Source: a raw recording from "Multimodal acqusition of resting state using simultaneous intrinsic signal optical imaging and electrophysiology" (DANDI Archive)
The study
Sensorimotor cortex of two anaesthetised squirrel monkeys was recorded at rest over 35 sessions, by imaging and a 32-channel linear electrode array at the same time, so that spontaneous blood-related fluctuations can be compared with local neural activity.

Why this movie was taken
It is one session of that collection, not chosen for what it shows, and may be uneventful. Adult male monkey CS, electrode site motor/premotor, no stimulus. No dye is used: 630 nm light reflected from the cortical surface is followed. Left: still reference photo of the surface vessels, repeated in every frame. Right: reflectance change; mid-gray is none, darker usually means more deoxygenated hemoglobin, brighter less, a slow, indirect sign of neural activity. Single cells are not resolved. Harsh black-and-white speckle is likely glare, the electrode or noise. The clip runs 0 to 159 s, 160 frames, about 1 s apart, from raw frames 1233-1552 of 1810 (2 Hz), 2 averaged per frame, with 0.7 px smoothing. The authors had already processed the signal, apparently filtering it to slow fluctuations. Fixed contrast, -0.045% to +0.045%. No motion correction was added. Electrode signals are not shown; spatial scale is not recorded; the view may be rotated or mirrored.

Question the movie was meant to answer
Does reflectance change across the cortical surface at rest, and if so where, how fast, and is any change shared between regions or vessels?

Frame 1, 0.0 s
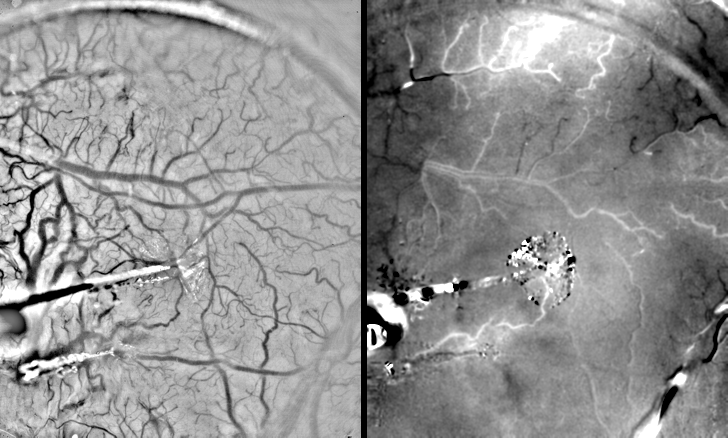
The system is the motor/premotor cortex of an anaesthetised squirrel monkey, seen through the pial vessels that feed and drain it. Arterioles branch over the surface and dive into the tissue, capillaries deliver oxygen to neurons and glia, and venules gather deoxygenated blood into the larger surface veins. When neurons become more active, they and neighbouring astrocytes signal arteriolar smooth muscle to relax, and within seconds inflow usually exceeds oxygen use and washes out deoxyhemoglobin. Even without stimulation, arteriolar tone fluctuates slowly, through neural drive, intrinsic vasomotion and systemic pressure or breathing; this recording asks whether such changes are local or shared.

At this moment the cortex is not hemodynamically uniform. Tissue near the cranial-window rim is strongly brighter, together with its branching vessels, consistent with less deoxygenated hemoglobin there, while a neighbouring territory and its small vessels are darker. Bright and dark balance to almost zero over the whole field, so each sign is probably relative to an average already subtracted. The long mid-field trunk and several tributaries are mildly brighter, yet a few adjacent branches are dark, so vessels are not all in the same phase. A second large vessel beside the trunk, obvious in the reference photo, shows no change, as expected of an artery filled with nearly saturated blood; the trunk is therefore probably a vein. The speckle around the electrode cannot be read as physiology. One frame cannot give direction or speed.

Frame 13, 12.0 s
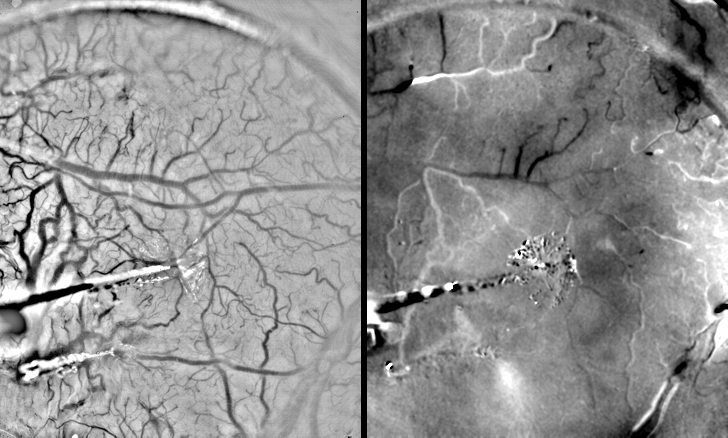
Local blood supply and oxygen extraction are rebalancing over seconds, but the territories do not change together. The bright tissue near the window rim persists for about 8 s, then largely fades by 12 s, while cortex at the opposite lateral margin of the view brightens with its vessels. This could be separate local cycles or a travelling change; no continuous front links them. A darker patch forms in tissue beside the electrode, probably reflecting local shifts in flow and oxygen use. A soft streak below the electrode also reverses from dark to bright by 10–12 s, but it follows no vessel and lines up with a second streak near the shank, so a shadow or out-of-focus object is as likely as blood.

The mid-field trunk turns from bright to dark within 2–4 s. Darkening then lengthens along one side branch away from the trunk, while branches on its opposite side brighten and later weaken. If these are venules, the dark extension runs against drainage, so it is not simply blood carried downstream; graded dilation is possible, since more blood volume also darkens a vessel. Opposite signs in neighbouring vessels show that their blood differs, but because the field average is held near zero they cannot exclude a pressure or illumination change shared by all of them.

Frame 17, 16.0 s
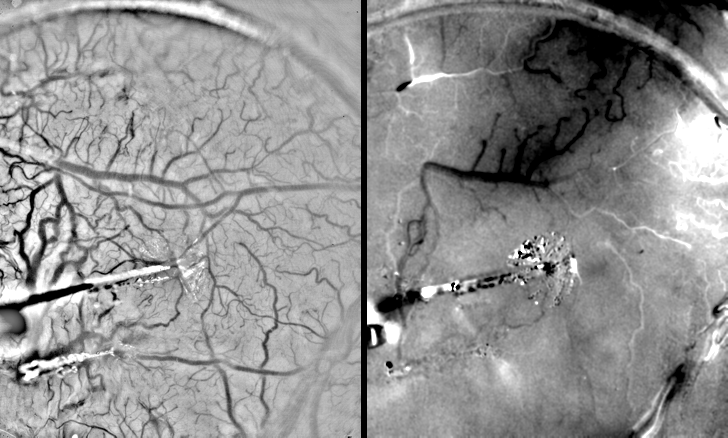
One cortical territory is becoming richer in deoxyhemoglobin while its neighbour loses it. Between 12 and 16 s, tissue from the mid-field trunk to the window rim darkens with its small vessels, while the lateral cortex brightens further. Oxygen extraction probably outpaces inflow in the first, and the reverse in the second.

The trunk now behaves like a vein draining the dark territory: it darkens from where the dark tributaries join, toward its thicker end. By 14–16 s the change rounds the bend into the inner descending vessels, as expected if deoxygenated blood is carried downstream, whereas the outer descending vessel grows brighter and must carry other blood. The earlier side-branch lengthening is therefore better explained by darkening of the tissue that branch drains than by graded dilation.

Along the rim, dark vessel loops beside the bright area lose their darkness as darkening intensifies farther along. That supports a travelling change, though staggered local cycles remain possible. The bright streak below the electrode and the dark patch beside it both weaken.

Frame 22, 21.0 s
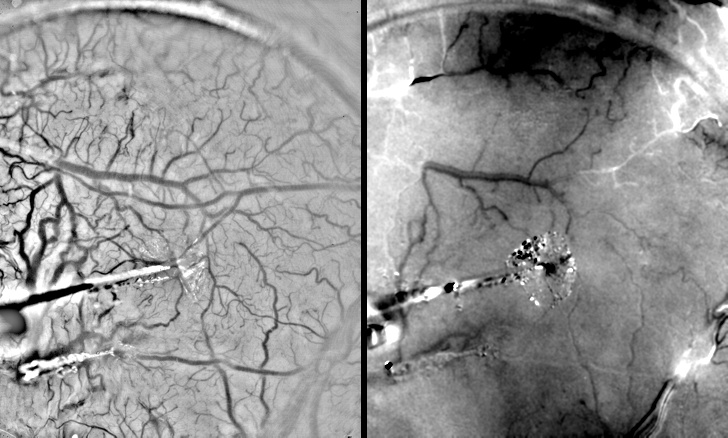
Blood supply is recovering around the mid-field trunk while deoxyhemoglobin builds up farther along the window rim. From 18 s the tissue beside the trunk lightens and its short tributaries fade almost to baseline, yet the trunk itself stays moderately dark, as expected of a vein still clearing blood from the longer tributary that remains dark.

Deoxygenated blood probably now leaves by a second route: a vessel near the rim turns from bright to dark between 17 and 20 s, starting where it meets the dark tissue and extending away from it.

The lateral cortex loses its excess brightness, and by 21 s small vessels at its margin are dark. Meanwhile brightness strengthens along the neighbouring rim vessels, behind the retreating darkness. This ordered succession favours a travelling oscillation of arteriolar tone or neural drive over unrelated local cycles, although slow-band filtering can exaggerate alternating signs. A thin branch beyond the trunk also reverses from bright to faintly dark, so the change reaches toward the electrode.

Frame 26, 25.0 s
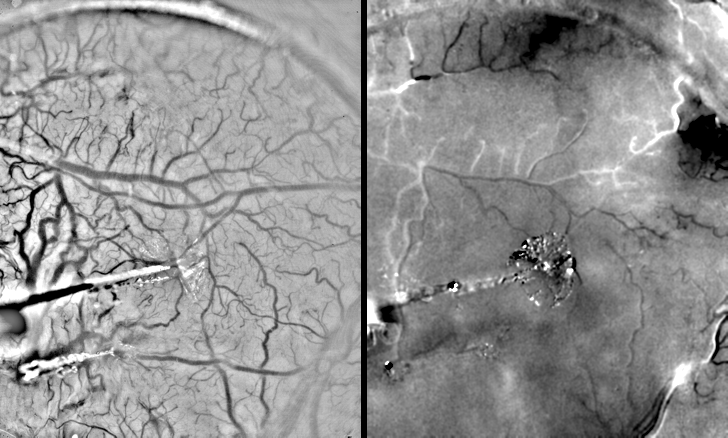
Blood in the mid-field venous network is becoming better oxygenated as the adjoining cortex recovers. The darkness near the rim retreats, and from 23 s the trunk's short rim-side tributaries pass baseline to become bright. Brightness also advances along the neighbouring side branch from the rim and reaches the trunk by about 24 s, as expected if this vein delivers blood with less deoxyhemoglobin. The trunk thins to a faint dark line, probably as brighter inflow mixes with, or streams beside, remaining dark blood.

The descending vessels beyond the bend turn bright by 24–25 s, before the trunk has cleared, so trunk outflow alone cannot explain them; other tributaries or local tone probably contribute.

The opposite phase is growing elsewhere. Branches beyond the trunk, near the electrode, darken clearly, and a patch at the lateral rim expands and saturates after its bright side vessel reverses at 22 s. Its sharp border beside a bright vessel suggests separate vascular supply or drainage, although an edge effect is possible.

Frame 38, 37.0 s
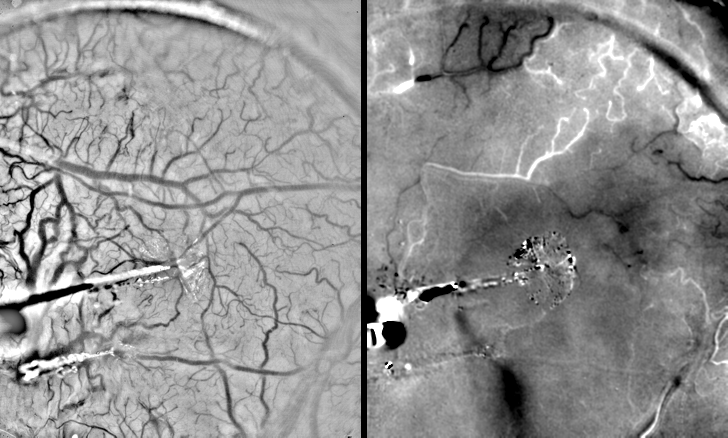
Each territory is cycling between low and high deoxyhemoglobin, with its veins following the tissue they drain. The trunk reverses from dark to bright by 27 s. Its rim-side side branch then fades from about 31 s, while the long tributary stays bright. By 37 s the trunk is bright only from that tributary's junction toward its thicker end, strong support for venous mixing downstream of a better-oxygenated territory.

Near the rim, dark vessels give way to bright loops at 29–31 s, then darken again by 35–37 s, about 12 s from one dark phase to the next. That is a little slower than the 0.1 Hz oscillations seen in human cortex (PMC6099526), which may be vasomotion; but processing leaves almost nothing above 0.1 Hz, so one such cycle cannot establish a vasomotor rhythm. Brightness appears next in vessels farther along the rim, again favouring a travelling change.

The lateral patch flips from dark to bright between 31 and 35 s as its neighbouring vessel darkens progressively away from it. Tissue around the electrode darkens. The streak below the electrode turns dark and extends in a straight line across the wire's reflection, further reason not to read it as blood. The outer descending vessel dims and turns faintly dark despite the bright trunk, while inner ones stay bright, so the two are fed differently.

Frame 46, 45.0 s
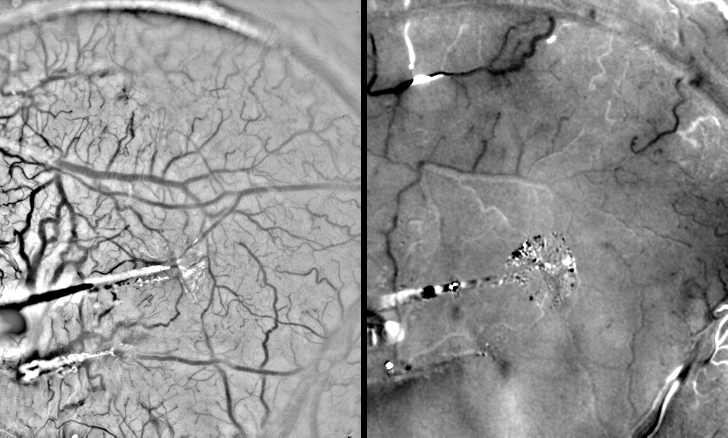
The cortex passes through another phase reversal, and the veins lag behind the tissue. Until about 42 s the opposition holds: tissue between the trunk and the rim stays rich in oxygenated blood, while cortex around the electrode and toward the lateral margin stays dark and its fine vessels fill in, joining the trunk at its upstream fork. From 42 to 45 s both territories return rapidly toward baseline, probably as inflow falls in one and recovers in the other.

The trunk's rim-side tributaries then darken, first near its thicker end, while the long tributary is still faintly bright. Because the rim loops darkened earlier, this order again fits a travelling change. By 45 s the trunk carries two streams: the wall where the short tributaries enter is dark, while the opposite wall stays bright beside a bright branch from the electrode side. Blood from different territories therefore probably flows side by side before mixing. Thin vessels beyond the trunk stay dark after their tissue lightens.

Darkness also lengthens along the rim vessel away from its loops, repeating the outflow route seen at 17–20 s. The outer descending vessel is dark throughout, with a small vessel meeting the bend from beyond the trunk, while the inner ones remain bright with the electrode-side stream. The dark streak below the electrode shrinks.

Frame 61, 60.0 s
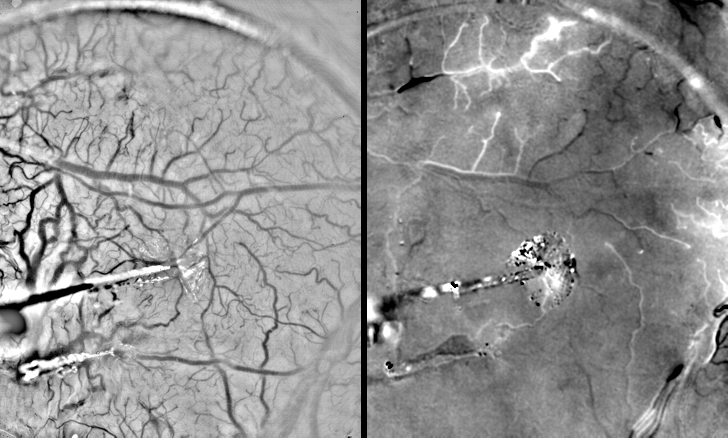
The cortex passes through a complete exchange of phase, and the trunk blends blood from territories at different stages. By 48–50 s, rim-side tissue darkens and its short tributaries turn the trunk dark from their junctions toward its thicker end, while the upstream trunk, filled from near the electrode, stays bright. Brightness then enters the long tributary at 52 s and the short ones by 55 s, so the whole trunk brightens. At 60 s the long tributary and upstream trunk are dark, leaving brightness only below the short tributaries: further strong evidence for drainage toward the thick end.

The better-oxygenated phase thus passes from tissue beside the electrode toward the rim, whose loops brighten by 58 s. This weakens the idea of one wave always starting at the rim; shifting local phase relations fit better, their drive unknown here.

Laterally, the bright patch turns dark by 55 s as its neighbouring vessel brightens, repeating their opposition, while tissue farther along the margin brightens by 58–60 s.

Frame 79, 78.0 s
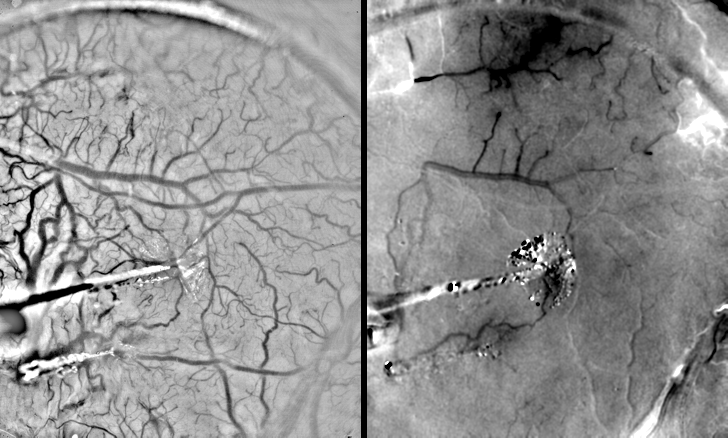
A low-oxygen phase sweeps across the trunk's rim-side cortex, and the veins report its passage in order. From 60 to 66 s the long tributary darkens strongly while the short ones stay bright. Their blood stays partly unmixed: brightness hugs the trunk wall where the short tributaries enter, beside a darker opposite stream. Such layered flow now explains the paired trunk lines at 0 s at least as well as calibre change or movement.

By 72 s the nearest short tributary is darkening, and by 75–78 s all are dark as the long one fades. The rim loops likewise darken from their far end by 72 s, and the tissue around them saturates by 78 s. This ordered recruitment suggests a spreading fall in inflow relative to oxygen use; its cause is not visible.

The trunk brightens at 69 s with its electrode-side input, then darkens with it by 78 s; the descending vessels follow. The rim outlet turns bright, then dark after its loops, as drainage predicts. Lateral cortex brightens again, in opposition.

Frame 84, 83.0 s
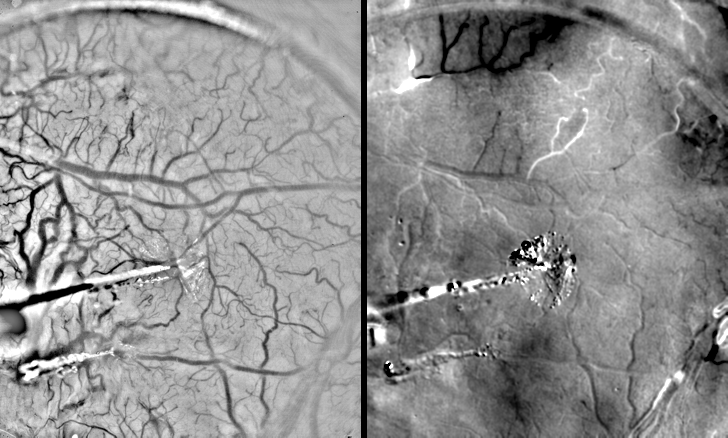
The cortex beside the trunk is recovering its oxygen supply, and the veins trace that recovery downstream. Tissue between trunk and rim brightens first. From 79 to 80 s the outer limb of the forked tributary, probably the long one, brightens, and by 82–83 s brightness reaches the trunk. The short tributaries stay faintly dark, so the trunk only fades toward baseline, as expected from mixing. Fine vessels nearer the rim brighten by 83 s.

Around the rim loops, tissue darkness shrinks while the loops darken, consistent with veins still holding deoxygenated blood. The outlet nevertheless loses its darkness, so other inflow probably dilutes it.

The lateral patch collapses from bright to dark by 82–83 s, just as brightness spreads along its neighbouring vessel away from it. Their repeated opposition may therefore be transit delay, the vessel carrying blood from the patch's earlier phase, rather than separate supply as suggested at 25 s. A darker focus also forms in tissue below the electrode.

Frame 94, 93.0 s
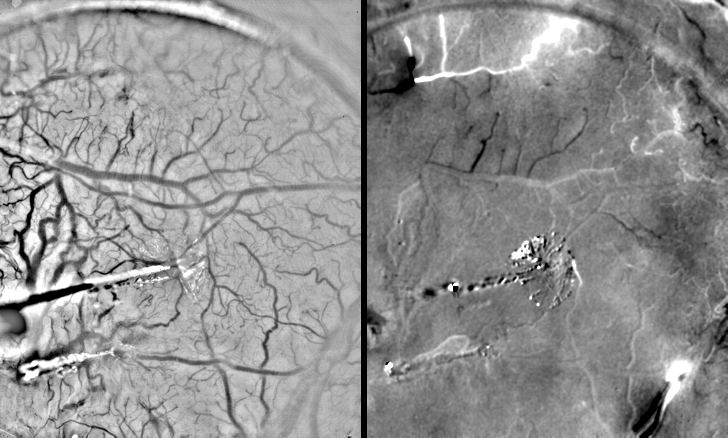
A well-oxygenated phase passes from the trunk-side cortex to the rim, and a low-oxygen phase follows it within seconds. Tissue around the forked tributary's outer limb brightens by 85–86 s. Brightness then concentrates at the rim by 88 s and runs along the loops' collecting vessel toward the outlet, while its side branches are still dark; these clear by 91–93 s. The collector is therefore probably a vein carrying newly oxygenated blood past slower-clearing tributaries. The outlet darkens at 88–90 s, perhaps receiving the loops' earlier deoxygenated blood, though separate inflow is possible.

The short tributaries brighten only briefly, around 88 s. Those nearest the trunk's thicker end darken by 91 s, the forked tributary by 93 s. At 60–78 s the long tributary darkened first, so this reversed order again argues against one fixed wave path. The trunk darkens below these junctions but stays bright upstream.

The descending vessels brighten together with an electrode-side branch that enters the trunk just before the bend, a likely candidate for their missing input. The lateral patch only begins to reverse: its rim-end limb and hooked vessel are bright by 93 s, while the vessel on its outer side is still dark.

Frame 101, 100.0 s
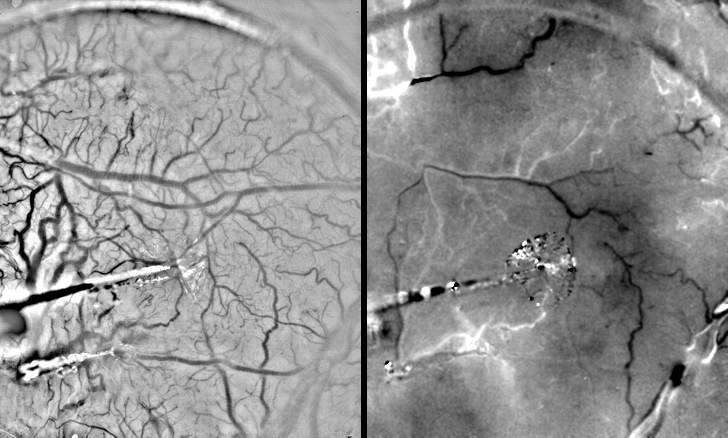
The cortex passes through another exchange of phase, and venous transit is clearer than before. The rim's collecting vein loses its brightness first at the loop end by 95–96 s; darkness then extends along it and reaches the outlet by 99 s, while tissue beyond the outlet turns bright. This follows the earlier oxygen-rich blood along the same path, strengthening its identity as a vein.

Between trunk and rim, inflow probably recovers: the forked tributary clears first and is bright by 99–100 s, while the thickest short tributary stays dark until about 98 s. The trunk nevertheless darkens upstream, because tissue beside the electrode had already darkened and its branches deliver that blood by 98 s. Brightness from the forked tributary hugs the trunk's rim-side wall, again showing layered flow.

The descending vessels split: one darkens with the trunk while its neighbour brightens, so they need separate inputs. Vessels below the electrode brighten, and the lateral patch darkens as its neighbour brightens.

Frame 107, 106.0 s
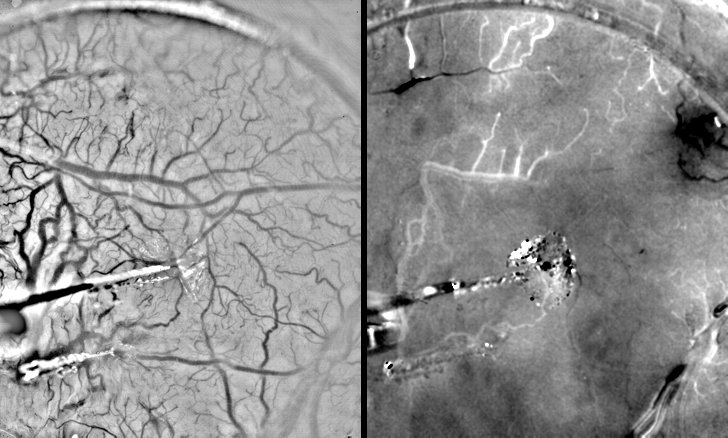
Oxygen supply is recovering on both sides of the trunk, in sequence. The short tributaries brighten from 101 s and their blood lines the trunk's rim-side wall by 103 s, beside a stream that is still darker, then fills the trunk by 106 s. Beyond the bend, the inner descending vessels are bright from the start, together with the electrode-side branch, while the outer one only fades from dark toward baseline. Electrode-side blood therefore probably leaves by the inner route. Upstream, the electrode-side branches and their tissue lose more than half their darkness by 106 s. These branches fade along their whole length without a clear front, so probably the surrounding tissue recovers broadly.

Near the rim, the loops turn bright from 102 s while their collecting vein keeps a dark outlet that darkens beyond its former end, again oxygen-rich blood displacing earlier deoxygenated blood.

The lateral patch goes the other way. Its branching vessels darken first, then tissue between them saturates by 105–106 s, while a vessel leading away darkens and finer vessels toward mid-field clear. This vessel-first order could reflect local venous pooling or dilation as much as extraction, though saturation at fixed contrast may hide earlier tissue change.

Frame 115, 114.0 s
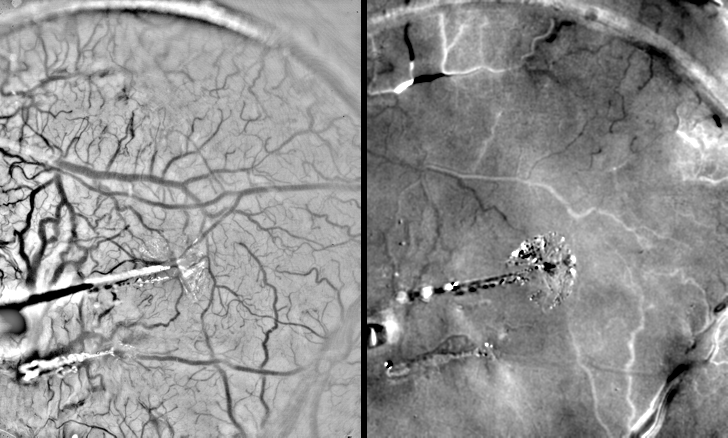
The cortex exchanges phase again, and veins now hold blood from successive tissue states. Deoxyhemoglobin rises beside the rim loops from 109 s, then in fine vessels laterally and toward the trunk by 113 s, probably as inflow falls behind oxygen use. The long tributary darkens toward the trunk, and the short ones fade. Upstream, the trunk instead brightens from 109 s, and by 114 s bright blood also fills a lateral feeder, suggesting recovery on the electrode side. The electrode-side branch darkens and the descending vessels lose their brightness.

Near the rim, the collecting vein darkens at its loop end while its middle stays bright and a dark segment remains ahead. Brightness at the outlet arrives by a separate side vessel, which then darkens from behind; this is probably the extra inflow suspected at 83 s.

The lateral patch clears tissue-first: its vessel stays dark until 111 s, then darkness retreats toward the rim as tissue brightens. The retreat does not by itself show which way the vessel drains, because recovery starting on the trunk side would look the same; brightness that ran from this vessel to the trunk at 21–25 s instead suggests drainage toward the trunk. Two long vessels below the electrode also brighten.

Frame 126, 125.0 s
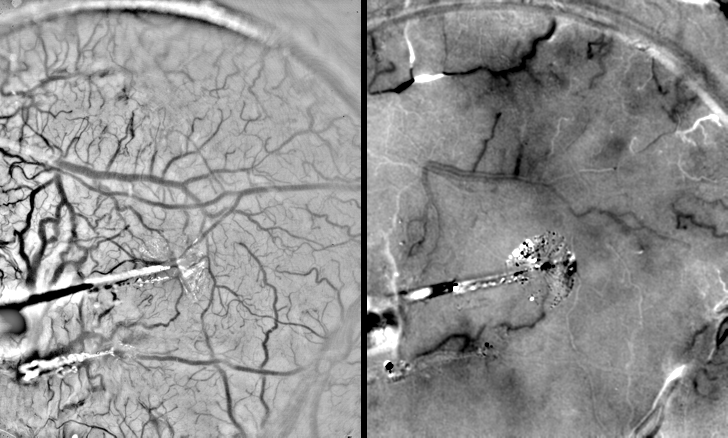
The cortex completes another exchange of phase, and the trunk's source blood can be followed from its finest feeders. Until 118 s tissue from the electrode to the lateral margin becomes richer in oxygenated blood, with the upstream trunk and the long vessels below bright, while rim-side cortex darkens. Inflow then probably falls: this tissue returns toward baseline by 123 s. Dark blood appears first in branches near the lateral margin (118–120 s), then in finer feeders, and fills the upstream trunk by 125 s. Downstream, the short tributaries had already darkened the trunk by 120 s, so its two halves reverse separately, as expected of one vein draining two territories.

Near the rim, darkness runs from the loops along the collecting vein, leaving one bright segment near the outlet, the inverse of 114 s. The lateral patch's tissue fades before its vessels, which stay bright longest at the rim end, as expected of veins still holding the patch's earlier oxygen-rich blood. The streak below the electrode reverses to dark, although a winding vessel nearby darkened several seconds earlier.

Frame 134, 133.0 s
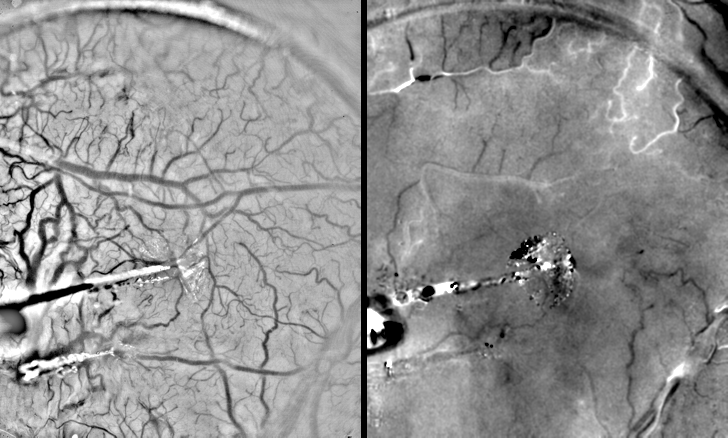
The oxygen-rich phase spreads through the rim-side cortex nearest the lateral patch, while the electrode-side and lower lateral cortex becomes richer in deoxyhemoglobin, so the two sides are again opposed. In the patch, vessels and tissue part company: by 128–130 s its hooked vessel is bright along its length and that brightness continues into a limb curving along the rim, yet the patch tissue loses its brightness and turns mildly dark, and the limb that met the rim turns dark by 132 s. The two limbs therefore probably drain different tissue.

The trunk's dark lateral feeders fade by 132 s even as a dark patch forms around them at 128–130 s, so vein and tissue need not keep a fixed order. The trunk then brightens near its upstream fork at 132 s and toward the bend by 133 s, although its short tributaries are still faintly dark, so upstream inflow probably dominates. Inner descending vessels are bright with it, while the outer one is dark.

The collecting vein turns bright by 132–133 s ahead of its dark side branches, leaving a dark segment near the outlet, as at 91–93 s. Long vessels beyond the electrode darken.

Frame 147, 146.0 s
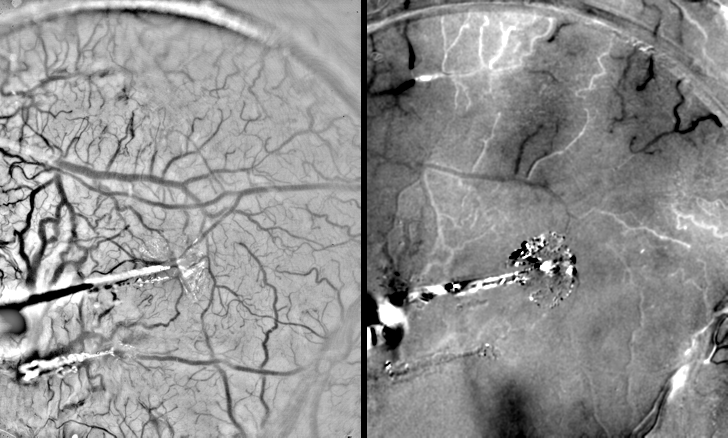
The cortex exchanges phase again: oxygen supply recovers around the rim loops and electrode, while the lateral patch becomes rich in deoxyhemoglobin. The patch's hooked vessel fades by 137 s and reverses by 140 s. It darkens at the hook and at the rim-side limb, with the join filling by 142 s and tissue between vessels darkening as they saturate. Darkening from both ends keeps the drainage direction unresolved.

Beside the trunk, one limb of the forked tributary darkens while the other brightens from its distal end at 140 s and reaches the trunk by 144 s, showing that adjacent veins drain tissue in different phases. The trunk still turns dark by 146 s, so its other inputs probably dominate. Yet its upstream lateral feeder brightens from the margin toward it, after electrode-side tissue recovers.

At the loops, tissue darkness peaks near 137 s and turns bright by 144–146 s. The collecting vein's dark segment moves into the outlet by 140 s with bright blood behind it, as at 102–106 s. Beyond the bend the descending vessels split: the inner one stays bright with the electrode-side branch that feeds it, beside a dark trunk, while the outer one stays dark.

